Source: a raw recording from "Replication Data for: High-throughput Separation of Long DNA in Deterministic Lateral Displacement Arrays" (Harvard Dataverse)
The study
The authors push purified, dye-stained DNA by pressure through PDMS micropillar arrays in which each row is slightly shifted, so that objects above a critical size may be moved sideways while smaller ones follow the flow. They test how DNA length, concentration and flow speed affect the sideways position. There are no cells; this is passive polymer transport.

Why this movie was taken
It is one of a set of inlet and outlet recordings of different DNA lengths, concentrations and pressures, used to plot lateral distributions. Here it is phage lambda DNA (48.5 kbp) at 117 µg/mL (1.4 times the overlap concentration), at 2000 mbar, about 17 mm/s in the gaps, at the array outlet. Sample enters along one side, next to DNA-free buffer. Grey is widefield fluorescence of YOYO-stained DNA; pillars (pitch about 18 µm, gaps 2.8 µm, row shift 1/50) are unstained. Flow is inferred to run bottom to top. One panel, 10x, 1.6 µm per pixel; 197 frames, 101.7 ms apart, 0 to 19.94 s, the whole recording. Exposure is 100 ms, so moving DNA is blurred, single molecules cannot be followed, and apparent pattern motion may be aliased. When flow started is unknown.

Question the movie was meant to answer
Where across the array width does the DNA leave at this concentration and speed, and does that change over time?

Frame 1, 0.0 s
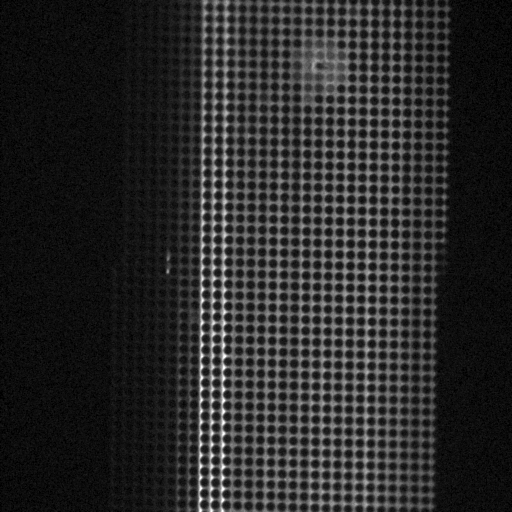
The system is phage lambda DNA, 48.5 kbp coils stained with YOYO, driven through a forest of pillars. Each row is offset by one fiftieth of the pitch, so a small object zigzags with the flow, while one above the critical size is bumped at each pillar and follows the tilted columns. For this geometry, the usual rigid-sphere estimate of that size is about 0.6 µm (formula in PMC7770818). A relaxed lambda coil is larger, but DNA is soft: at about 17 mm/s, shear in the gaps should stretch it far from its resting shape. Above overlap, neighbouring coils also interpenetrate, so they may not behave as independent particles. The recording asks where DNA leaves under these conditions, and how steadily.

DNA already occupies most of the outlet width. YOYO signal fills the lanes up to one wall, peaks in three adjacent lanes at the stream's opposite border, then falls steeply to a faint level over the remaining columns. The filled wall is probably the sample's side: in other outlet recordings of this device, dilute DNA stays beside it at 500 mbar and exits in a band far from it at 10 mbar. The border would then hold the most displaced DNA, beside a broad plateau of less displaced DNA. Flowing molecules pass through much of the field within one exposure, so the lanes are time averages. The compact streak in the dim region is probably DNA held on the posts. The glow within the plateau is different: the pillars inside it are themselves lit, and it sits at the same place in recordings at other pressures and concentrations, so it is probably a flaw where stained solution passes over unsealed posts.

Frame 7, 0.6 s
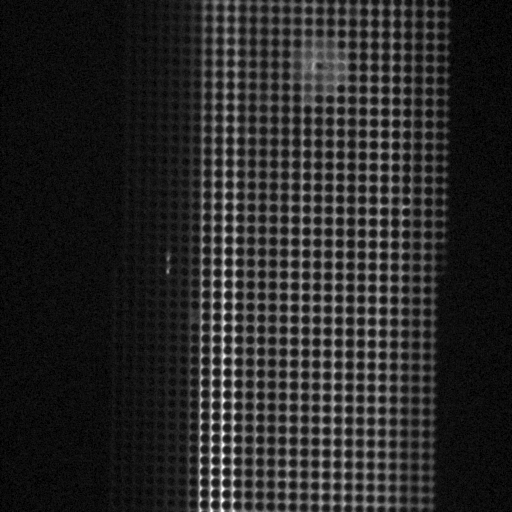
The DNA-rich border is not fixed: within about half a second its load spreads one lane further into the stream. The outermost of the three crowded lanes loses about a quarter of its YOYO signal already in the first 0.2 s and stays low. The second and third dip more mildly, lowest near 0.4 s, and the third has recovered by 0.6 s. Meanwhile the next lane inward brightens by more than half, leaving four enriched lanes with the third strongest. The faint lanes just outside the border also dim. The plateau still reaches the sample-side wall, so DNA across most of the width exits much as before.

The fourth lane fills first in the upstream part and about one frame later downstream, so the redistribution began upstream and was carried here. Such patterns cross the field in roughly 0.1 s, slower than the nominal gap speed implies, since molecules slow between the gaps. A shifting sample–buffer interface or uneven DNA supply could cause the change. So could elastic flow fluctuations, since coils above overlap store stress when stretched; this interval cannot separate these, or tell drift from fluctuation.

The streak in the dim region stays put against the flow, supporting DNA caught on pillars.

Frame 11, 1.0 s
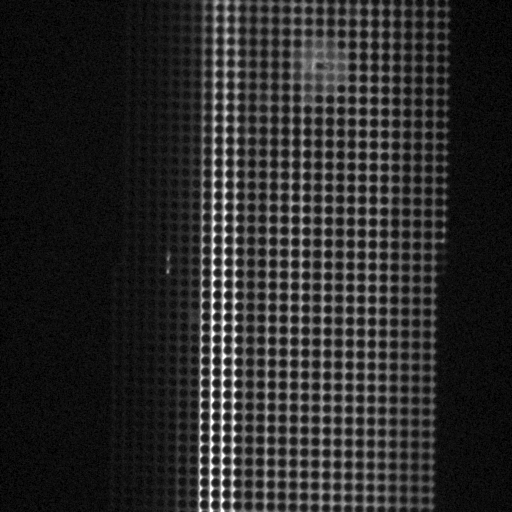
The DNA-rich border refills instead of drifting away. YOYO signal rises over several frames, from 0.7 s, and by 1.0 s the second and third lanes carry a heavy load and the fourth stays enriched, while the first is only beginning to recover. The border remains in the same lanes and DNA still leaves across the plateau to the sample-side wall. Its load therefore fluctuates over a few tenths of a second, which weakens the idea of a steady shift. One faint lane well outside the border brightens at 0.8 s and dims again within a frame or two, perhaps a brief leak past the border.

The enriched lanes keep to single pillar columns along the whole visible length, as expected for bumped molecules; zigzagging DNA would slip about one column over this distance. The first and fourth lanes are brighter upstream than downstream, relative to their usual level. Both are gaining DNA, so this is probably the next part of the refilling pattern entering from upstream rather than DNA slipping between columns. Pulsed supply or elastic fluctuations upstream could produce the refilling. The held DNA stays put.

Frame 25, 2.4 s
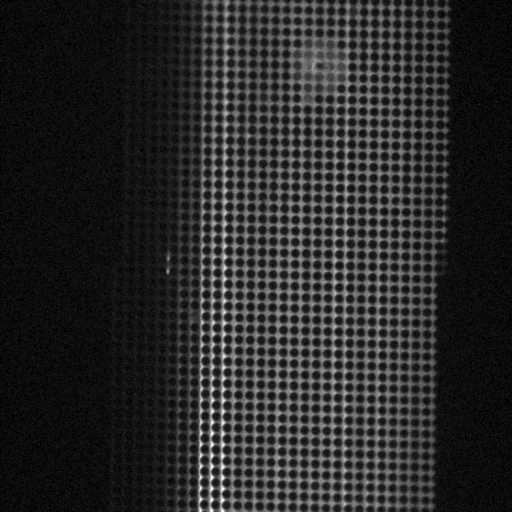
The DNA-rich border keeps its place but cannot hold a steady load. YOYO signal stays high to about 2.0 s, with the share among lanes changing: the fourth lane is enriched at 1.2 s, the second dominates from 1.5 to 1.8 s, and the fourth is enriched again at 1.8 and 2.2 s. From 2.1 s the border thins, and by 2.4 s it holds about a quarter less than at 1.9 s, in three modestly enriched lanes, while the plateau still carries DNA to the sample-side wall.

The lanes beside the border do not gain what it loses: those just inside and the faint lanes outside change only slightly, and the plateau stays level. Less DNA is therefore reaching the border, rather than the same DNA spreading into its neighbours. Uneven supply, clumps, or DNA briefly delayed upstream would fit. Elastic flow fluctuations among overlapping coils could also bunch DNA along the stream, so they are not excluded. This second loss of load, after the one near 0.6 s, favours irregular fluctuation over drift. The DNA held on pillars barely changes.

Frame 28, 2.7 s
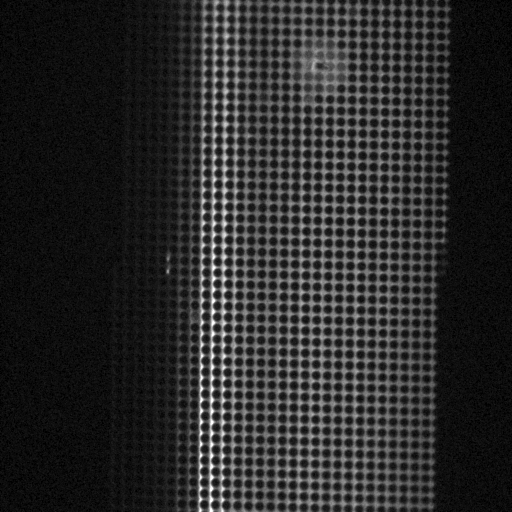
DNA gathers back into the border within about 0.3 s, so the thinning at 2.4 s was another brief dip. YOYO signal in the first three lanes rises by 2.5 s and is heavy by 2.6 s, with the fourth lane joining. By 2.7 s the load sits mainly in the first two lanes upstream, but spreads over four lanes downstream.

The refilling travels along the array. At 2.6 s the richer, four-lane pattern is strongest upstream; one frame later it has reached the downstream half, while the upstream part already carries the next pattern, poorer in the third and fourth lanes. This order supports bottom-to-top flow, and a delay of about 0.1 s is what carriage along the columns at several mm/s would give. The uneven border at 2.7 s is thus probably two successive batches of DNA seen at once, with no need for DNA to change column within the field. The field itself cannot show whether supply or elastic flow upstream made these batches. A small hook of signal around a border pillar at 2.6 s is gone by 2.7 s, possibly DNA snagged briefly.

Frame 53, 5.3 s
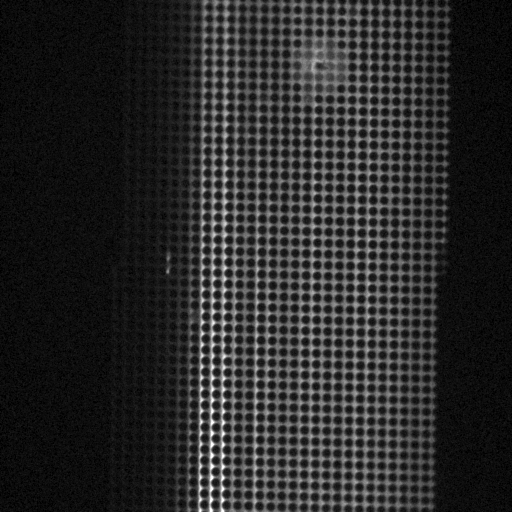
The border still holds its position while its DNA load rises and falls, so the outlet pattern looks like a steady mean with strong fluctuations. YOYO signal is heaviest in the first and third lanes near 3.1 to 3.2 s, weakens by 3.5 s, recovers from 3.8 to 4.3 s with the first lane rich, dips again at 4.5 s and regains a moderate load by 5.1 s. The first and third lanes often exceed the second, so DNA is shared unevenly among neighbouring columns.

Single lanes inside the plateau also become enriched, each for about one frame: one deep lane by 40% at 3.7 s, another more weakly at 4.1 s, and one nearer the border by a third at 5.3 s. DNA is therefore probably bunched locally within the stream, which a shifting sample–buffer interface alone would not easily explain; small clumps, uneven concentration or elastic flow instability would.

The border's upstream half is the brighter in every frame here, so this contrast is a standing one. Steady inward leakage could contribute, but the same columns weaken downstream by a similar amount at 500 mbar, where no dense border forms, so illumination or focus probably accounts for much of it. DNA held on the pillars stays put.

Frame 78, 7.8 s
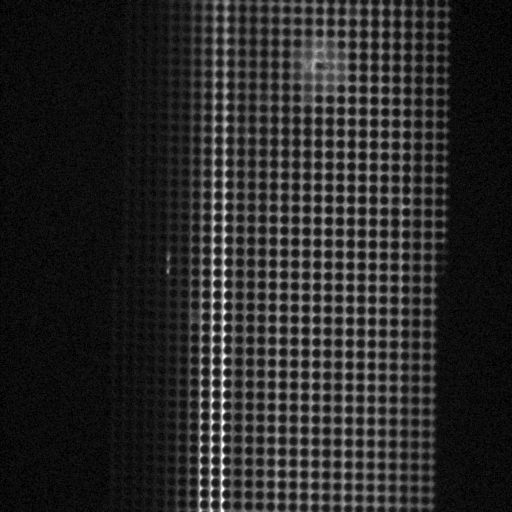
The border keeps its place but changes which lanes carry its DNA. Three lanes hold most of the load from 5.5 to 7.3 s, apart from a brief dip at 6.0 s, with the balance shifting between the second and third. YOYO signal weakens from 7.4 s and is lowest at 7.7 s. At 7.8 s DNA is concentrated in the second and third lanes, with the first comparatively poor. The enriched plateau lane of 5.3 s is gone by the next frame, so such bunching is short-lived.

The first lane empties from 7.5 s and is poorest at 7.7 s. At 7.8 s its upstream end has begun to refill while the rest is still poor, and the third lane likewise brightens from its upstream end. With bottom-to-top flow this is the next batch of DNA arriving, so the upstream–downstream difference does not require DNA to slip between columns. As the first lane empties at 7.7 s, one faint lane three columns outside the border brightens for a frame, perhaps a small leak toward the buffer.

Across the plateau, DNA still exits up to the sample-side wall. Neither lasting drift nor progressive loading appears, and the DNA held on pillars does not visibly accumulate.

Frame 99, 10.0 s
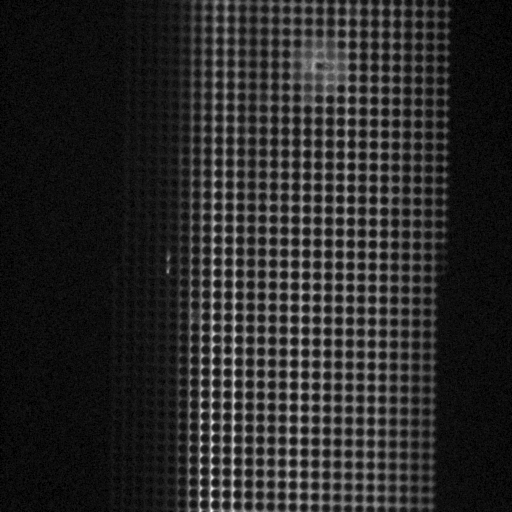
The border gathers DNA for more than a second and then lets it spread out. Four lanes are loaded from 8.0 to 8.2 s, and YOYO signal is concentrated in about three from 8.3 to 9.6 s, interrupted by a brief dip near 8.8 s. At 9.6 s the third lane is strongest and the lanes just inside it are distinctly poor in DNA. The first lane then empties, and by 10.0 s the contrast has nearly collapsed: the border holds its smallest load so far, enrichment is modest and spread over about five lanes, including one just outside the main three, while the depleted lanes have filled to near the plateau level.

At this last step the third lane loses DNA within one frame as the three lanes inside it gain at least as much, so border and neighbouring lanes here do exchange DNA; a simple drop in supply would not refill the inner lanes. The preceding loss from the first lane has no such match and may be a fall in supply. Elastic flow fluctuations among overlapping coils could mix DNA sideways upstream, but an unsteady inlet interface remains possible.

DNA still exits up to the sample-side wall, and the DNA held on pillars shows no clear accumulation.

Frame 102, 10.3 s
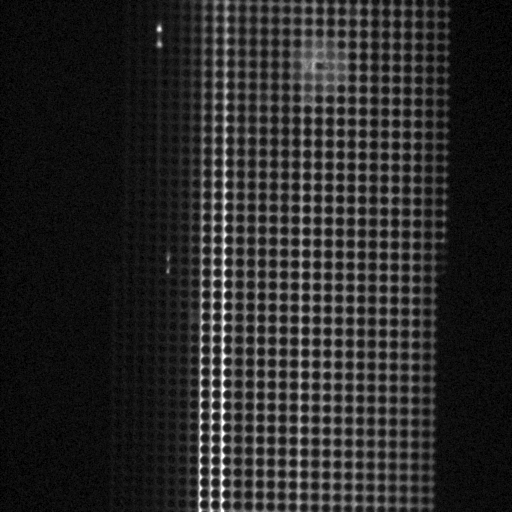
DNA regathers into a narrow border within about 0.3 s, so the spreading at 10.0 s was another brief relaxation. By 10.1 s YOYO signal is concentrating in three lanes, first at the upstream end, and the pattern then travels downstream. By 10.3 s the third lane is heavily loaded along the visible length, while the first and second have regained a moderate share. The lanes flanking these three lose signal on both sides, together nearly as much as the border gains, so DNA is probably being focused from either side rather than merely supplied. Elastic flow fluctuations in the overlapping coils could do this upstream, but a moving inlet interface is not excluded. The wide plateau still exits up to the sample-side wall.

In the dim, DNA-poor region, a new pair of bright spots appears at 10.3 s near the downstream end, where nothing was visible a frame earlier. Freely flowing DNA would smear along its column within one exposure, so this is probably a DNA clump arriving and catching on neighbouring pillars, at least briefly. The older held streak stays put.

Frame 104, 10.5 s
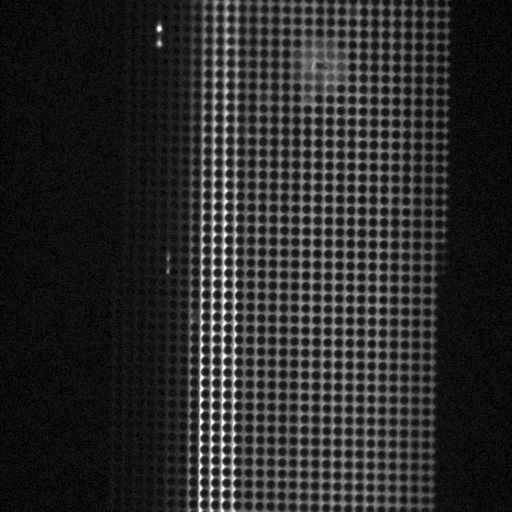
The border widens by one lane without losing its load, unlike the relaxation at 10.0 s. Three lanes still carry most of the DNA at 10.4 s, with the third becoming less dominant as the first two fill. The fourth lane has begun to brighten at 10.4 s and by 10.5 s has joined along nearly the whole visible length, further ahead in the upstream half. The lane just outside the border has brightened too. The lone enriched plateau lane fades over the same interval.

The fourth lane fills over about two frames, upstream before downstream, so the DNA probably crossed over upstream and was carried in. At a row shift of 1/50, zigzagging DNA slips one column about every 50 rows, roughly this field's length, so a short lapse in bumping would suffice. But the border gains DNA while both flanking lanes gain as well, which fits a richer pulse of DNA best; elastic flow fluctuations or a shifting inlet interface remain possible.

The paired spots persist at almost the same place in all three frames, settling by less than a micrometre downstream, which strengthens the reading of DNA caught on pillars.

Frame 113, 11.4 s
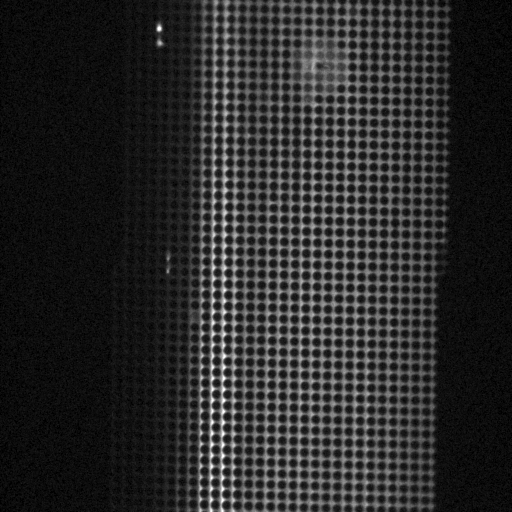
The border's widening is brief: the fourth lane loses most of its extra DNA by 10.7 to 10.8 s, leaving the load in three lanes. These stay heavily loaded through 11.1 s. At 11.2 s the fourth is enriched again while the first drops sharply, and by 11.4 s the border has relaxed: the second and third lanes now dominate, and the fourth and the lanes just inside it have gained DNA.

The gain in these inner lanes amounts to more than half of what the border loses, so this again fits DNA being less tightly focused upstream, with some fall in supply possible as well. The first lane empties along its whole visible length, so it received less DNA rather than leaking within the field. Elastic flow fluctuations remain a plausible driver, but an unsteady inlet interface could contribute.

DNA still exits up to the sample-side wall. The paired spots have now held their place for about a second against fast flow, so this DNA is probably firmly caught on the pillars.

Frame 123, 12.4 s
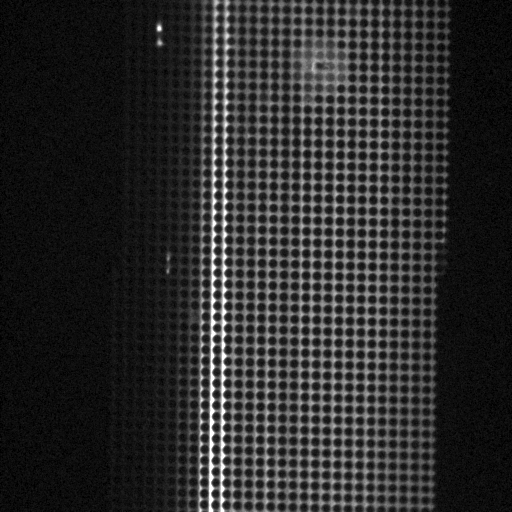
The border reloads and then narrows, gathering most of its DNA into two lanes. The relaxed state of 11.4 s does not recover smoothly. At 11.6 s the third lane leads, with some DNA in the fourth, and the load is still modest at 11.7 s. It refills across about four lanes at 11.9 s. From 12.1 s YOYO signal rises in the second and third lanes, and by 12.4 s these two are heavily loaded along the whole visible length, the heaviest load so far.

Zigzagging DNA would slip about one column over this length, so the sharp, continuous lanes suggest that much of this DNA is being bumped. The first lane stays poor and the fourth has returned to about plateau level, but the lanes just inside the border are slightly richer than usual at 12.2 to 12.4 s, not depleted. The border therefore gains without draining its neighbours, which fits a richer pulse of DNA arriving in two columns better than focusing from both sides; a shifting inlet interface could contribute.

The broad plateau still exits up to the sample-side wall, so most of the width is not cleared. The paired spots of DNA remain caught.

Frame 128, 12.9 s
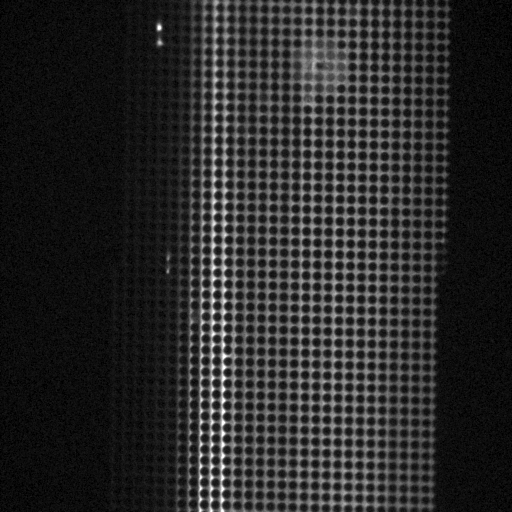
The border sheds its heavy load over about half a second, mostly without passing it to its neighbours. The two loaded lanes of 12.4 s peak at 12.5 s. The third lane then loses YOYO signal at 12.6 s and the second at 12.8 to 12.9 s. The first lane gains only slightly and briefly, near 12.8 s. By 12.9 s the upstream half shares a near-average load among three lanes, with the lane just outside brightened. The lanes just inside stay near plateau level, unlike the inward refilling at 10.0 and 11.4 s.

The small outward gain, about a fifth of what the border loses, may be some DNA leaking toward the buffer, as a small outward shift of the sample–buffer interface would give. Most of the change fits the end of a DNA-rich pulse. Downstream at 12.9 s the second lane is still relatively rich while its upstream part has already fallen. With bottom-to-top flow this is the tail of the pulse leaving, not better retention in that column.

DNA still exits up to the sample-side wall. The paired spots slip downstream by less than a micrometre at 12.8 s but stay caught.

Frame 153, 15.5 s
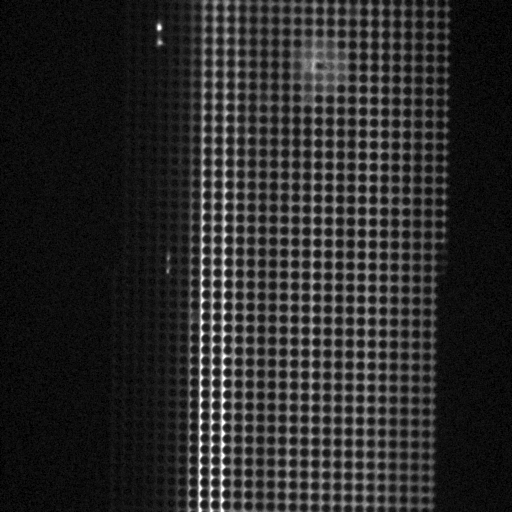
The border stays modestly loaded until about 13.5 s and then refills in the same lanes, so the outward leak at 12.9 s was a passing excursion, not a lasting shift of the interface. At 13.3 s the border is weak while one lane deep in the plateau is enriched by about a quarter for a single frame; a small clump passing along that column would explain it as well as bunching by elastic flow. YOYO signal returns over four lanes by 13.7 s, then concentrates mainly in three, heavily loaded at 14.6 s and still rich in the third at 15.1 s. The lane just outside is poor at 14.6 s but brightens at 14.8 to 15.1 s, so outward leakage comes and goes.

By 15.5 s the first lane has become one of the richest along the whole visible length, as a new load arrives in that column. Its downstream end is fainter than its upstream end in the usual proportion, so its retention has not visibly changed; more DNA is simply entering it. A faint lane further toward the buffer also brightens briefly at 15.3 s.

DNA still exits up to the sample-side wall, and the caught DNA stays put.

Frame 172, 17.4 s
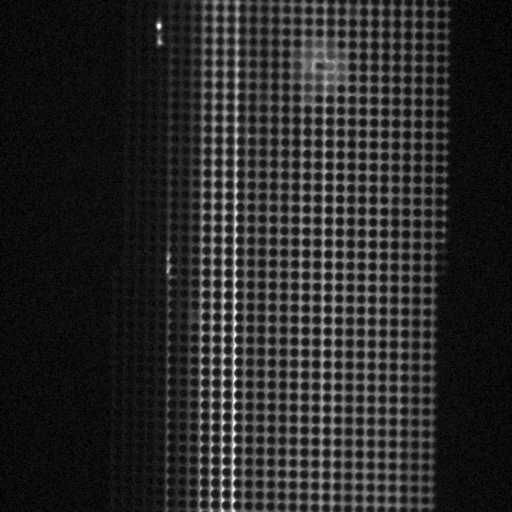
The border holds its load mainly in the first three lanes for over a second and a half, then reorganizes within about 0.3 s. At 17.4 s the fourth lane leads along the whole visible length and the first three have lost YOYO signal. The fourth lane gains well under half of what those three lose, and the lanes just inside stay poor, so part of the DNA is refocused one column inward while the border as a whole receives less.

Twice in this interval a separate lane lights up in the DNA-poor region, three columns outside the border: over about three frames near 16.3 s, while the border is well loaded, and again at 17.4 s as it reorganizes. DNA thus escapes outward independently of the border's state, which a one-way shift of the sample–buffer interface would not explain; clumps or short bursts released upstream fit better. The caught streak lies in this same column and brightens as the DNA passes, then returns to its earlier level after the first escape, so little of that DNA visibly snags.

A plateau lane is enriched at 17.1 s. DNA still exits up to the sample-side wall, and the paired spots slip a micrometre or two downstream, mostly near 15.7 s, without coming loose.

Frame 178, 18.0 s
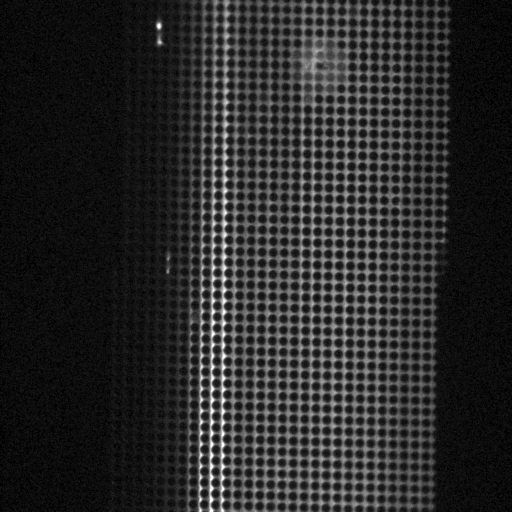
The fourth lane's lead at 17.4 s passes within a frame or two, but the border stays poor for about half a second before it refills. At 17.5 s the fourth lane remains enriched downstream but has already faded upstream, where the third now leads. With bottom-to-top flow this is the tail of that pulse leaving, not DNA slipping inward. From 17.6 to 17.9 s the second and third lanes carry most of a reduced load and the first is poor. By 18.0 s the second and third are heavily loaded and the first has regained nearly its usual share upstream; the downstream half follows with a delay, as newly arriving DNA would.

The escaped lane in the DNA-poor region fades at 17.5 s and is gone by 17.6 s, and the caught streak dims with it, so little of that DNA visibly snagged. A brief clump or burst fits better than a lasting leak. Within the glow in the plateau, bright shapes change as enriched lanes enter it, as expected for stained solution running over and around flawed posts. DNA still exits up to the sample-side wall.

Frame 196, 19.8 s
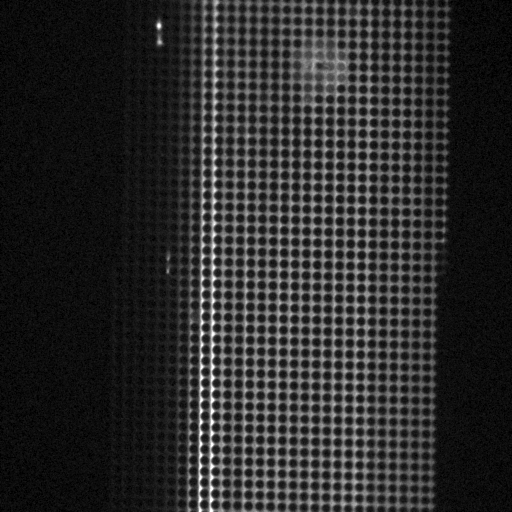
The border ends this interval in the same place but with a new split of its DNA: the load now sits in the two outermost of its three main lanes. Over the previous second and a half it kept reshuffling. The third lane led at 18.6 s, some DNA spread to both sides at 18.9 s, reaching a faint lane three columns outside the border that lit up again at 19.0 s, and four lanes were loaded at 19.2 s. At 19.5 s three were heavily loaded and a plateau lane was briefly enriched. The third lane then emptied from its upstream end at 19.7 s. By 19.8 s it has dropped to about plateau level while several lanes just inside have filled by more than it lost, so DNA is probably focused less strongly from the inner side and has moved inward upstream.

A small outward interface shift could add to this, since the lane just outside is also rich, but repeated reversals speak against lasting displacement. Elastic flow fluctuations or pulsed supply upstream remain possible. Over 20 s, DNA leaves from this border to the sample-side wall, unsteadily but without lasting drift. The paired spots and streak remain caught without visible growth.

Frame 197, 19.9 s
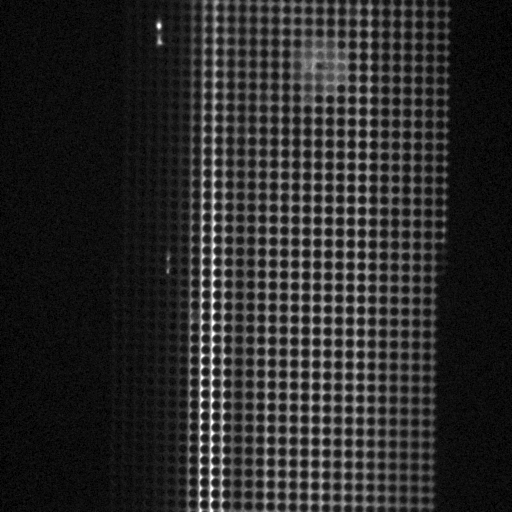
The border starts regathering DNA into its third lane, beginning to undo the split of 19.8 s within a single frame. The third lane regains YOYO signal, most at its upstream end, though it is still well below its usual load. The fourth and fifth lanes become poorer, again mainly upstream. This fits DNA being focused outward from the inner side, though it does not prove it. The first two lanes stay loaded, and the lane just outside the border stays unusually bright, so some DNA also remains spread toward the buffer.

The new pattern is clearest upstream, as expected if it has only partly travelled along the columns: patterns need about 0.1 s to cross the field, so each frame mixes arriving and leaving DNA.

The recording ends mid-fluctuation: DNA still exits from this border to the sample-side wall, around a stable mean position. Elastic flow fluctuations could drive this, but lanes also fluctuate over tenths of a second in dilute lambda DNA at 500 mbar, where coils do not overlap, so pulsed or clumped supply is at least as likely. The caught DNA stays put.

